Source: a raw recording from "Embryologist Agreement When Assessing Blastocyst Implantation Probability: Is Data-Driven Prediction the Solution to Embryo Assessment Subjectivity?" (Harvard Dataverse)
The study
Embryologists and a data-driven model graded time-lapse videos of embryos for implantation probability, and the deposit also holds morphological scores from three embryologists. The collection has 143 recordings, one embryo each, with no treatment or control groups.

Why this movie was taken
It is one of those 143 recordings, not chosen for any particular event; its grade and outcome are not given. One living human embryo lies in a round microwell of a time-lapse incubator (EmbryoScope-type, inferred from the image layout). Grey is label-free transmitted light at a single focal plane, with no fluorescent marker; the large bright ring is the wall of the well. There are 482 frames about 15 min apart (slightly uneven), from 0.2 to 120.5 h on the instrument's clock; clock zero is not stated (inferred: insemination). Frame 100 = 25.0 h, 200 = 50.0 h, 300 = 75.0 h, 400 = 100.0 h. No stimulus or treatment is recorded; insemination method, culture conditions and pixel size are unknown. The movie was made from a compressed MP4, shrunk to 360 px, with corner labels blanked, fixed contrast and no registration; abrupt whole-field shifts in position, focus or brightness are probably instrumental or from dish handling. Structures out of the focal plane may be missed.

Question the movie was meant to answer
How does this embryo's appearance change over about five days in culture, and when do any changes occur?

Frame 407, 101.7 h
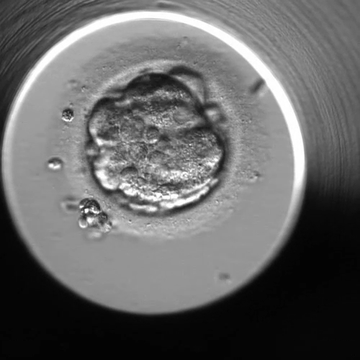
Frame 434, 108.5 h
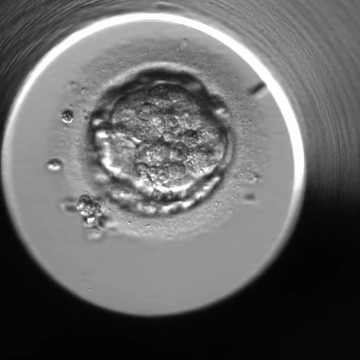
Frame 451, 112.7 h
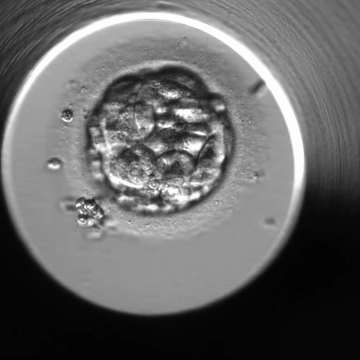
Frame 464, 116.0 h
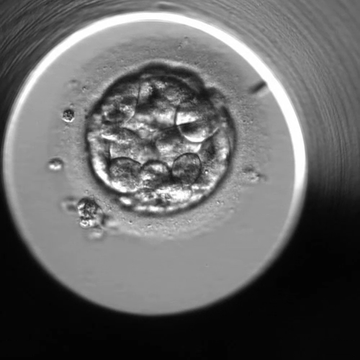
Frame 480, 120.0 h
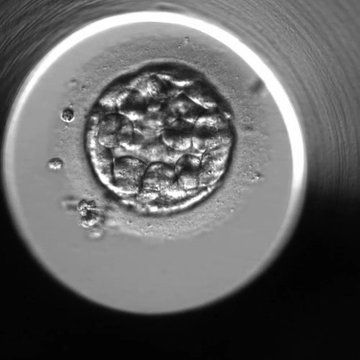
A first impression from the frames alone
The loosening morula reopens its cleft repeatedly beside the same trapped bodies. Seen: a cleft or notch ends next to the same group of bright peripheral bodies at about 99.7, 101.7, 103.2, 106.7 and 110.0 h, between episodes of smoothing such as 108.5 h. The outline is still notched beside those bodies until about 119 h. Inference: random decompaction should open at different places, so a fixed site suggests a local weak point. Excluded fragments could wedge or tether the cells, a junction there may never have matured, or the two lobes may be descendants of different early blastomeres that adhere poorly. Recompaction is known in human morulae; the repeated location is what deserves a second look.

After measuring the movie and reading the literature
One long-lived cleft, not a repeatedly reopening one
In one day-5 human embryo a single groove stayed open for about ten hours, closed for about half an hour and returned once near the same place; bodies trapped beside it had been there for hours before it opened, so their presence alone did not open it, but whether they play any part is untested.

The tests that would settle cause cannot be run here: other focal planes, cell tracking through compaction, adhesion imaging and a large set of morulae with and without fragments. What can be tested is when the cleft is open and whether bodies come first.

The embryo is fragmented. It compacts at about 90-93 h, parts into lobes at about 98 h and cavitates from about 110 h. The first reader proposed that its cleft reopens repeatedly beside the same trapped bodies. The cleft exists at the times given, but it does not reopen repeatedly. When 64 frames were shuffled and scored without labels, it was absent in 13 of 13 frames 380-392, present in 42 of 42 frames 393-434 (six faint), absent in 2 of 2 frames 435-436, and present again in 6 of 6 frames 437-442. This is two openings, one reopening, in one embryo. The scorer knew the movie. Because only one plane is seen and the texture in focus shifts near the closure, the closure itself could be a focal effect. Registration is unlikely to matter: shifts are 3 px or less.

An automatic dark-band tracker put the cleft at 10-28 degrees, but it failed its negative control and changed with radius and centre, so the angle is approximate.

The notch seen until 119 h is different: a dent in a cavitating blastocyst where a body is caught against the zona, gone in the last frame.

Bodies appear at frames 369-371, about 5.5 h before the cleft. They move some 50 degrees and the cleft follows them little (r = 0.20), although they remain near it. Another body arrives at about frame 411, so the group changes. Clefts also open at three other places. The presence of bodies is therefore not enough to open a cleft; a later wedging role is untested. Pooling of loose fragments in a pocket made by the cleft is an inference.

In three other movies, lasting notches or excluded lobes occur in 3 of 3, and reopening beside bodies was shown in 0 of 3. ECGF_391 shows a notch without visible fragments; UFFW_1099 has fragments near its cleft, which goes the other way.

Decompaction and recompaction are reported in 168 of 281 human morulae, sometimes repeatedly (PMC9883889), and fragments disturbing cell contacts is in print. The record does not mention it; the source paper was not available. A right-side cleft before compaction keeps a lasting weak boundary possible but untested. The finding is ordinary partial decompaction.

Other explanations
1. Bodies wedge or tether the cells. For: a body lies beside the cleft in both openings; a review says fragments can disturb contacts. Against: bodies precede the cleft by about 5.5 h, cleft angle follows them little (r = 0.20), clefts open elsewhere. Delayed wedging, or wedging by the later-arriving body during 412-434, is not excluded. About 15%.
2. Fixed weak junction or poorly adhering lineages. For: a right-side cleft at 354-356 and reopening near the same angle. Against: the mass looks fused at 368-388; one reopening after two closed frames may be incomplete closure; cells cannot be followed. About 15%; not testable here.
3. Focus or single-plane effect. The texture in focus changes at 432-440, so the closure at 435-436 may be a shift out of plane: about 25%. Then there would be no reopening at all. For the main cleft under 3% (sharp lobe outlines, shifts 3 px or less).
4. Cell division. The upper lobe splits at 427 and 28.5% of decompacting morulae show it with division. Too brief for a ten-hour cleft; contribution about 15%. Mitosis was not scored.

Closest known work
Nearest: PMC9883889 (opened): 281 human morulae imaged every 15 min; 168 (59.8%) decompact and recompact, 17.8% of these more than once. Same: the process seen here. Differs: the passages read do not map cleft position or relate it to fragments. What is left as new is only one embryo's description of a cleft returning near the same place, once.
PMC8836137 (opened): review; fragments can lead to abnormal compaction and disturb cell contacts. Same: the wedge idea. Differs: no cleft tracking in the passages read.
PMC10772106 (opened): excluded and extruded cells in 835 blastocysts; cleft site not in the passages read.
PMC6521525 (opened): early blastomere movement and compaction; no cleft site in the passages read.
PMC13059644 and PMC11092204 (not opened; abstract openings): fragmentation and outcome.

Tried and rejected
A polar kymograph with the wrong centre (165,158) was discarded and redone at (138,160). The dark-band tracker failed its negative control and depended on radius and centre. The darkest angle per frame was often out-of-focus debris near 165-170 or -130 deg. Body tracking may switch between bodies at 395-418. Earlier reading of the closure as 433-436 was changed to 435-436 by the shuffled score. A clustering test was not run: two openings are too few. Tests needed for a cause (other focal planes, cell tracking, adhesion or myosin imaging, many movies with and without fragments) could not be run.

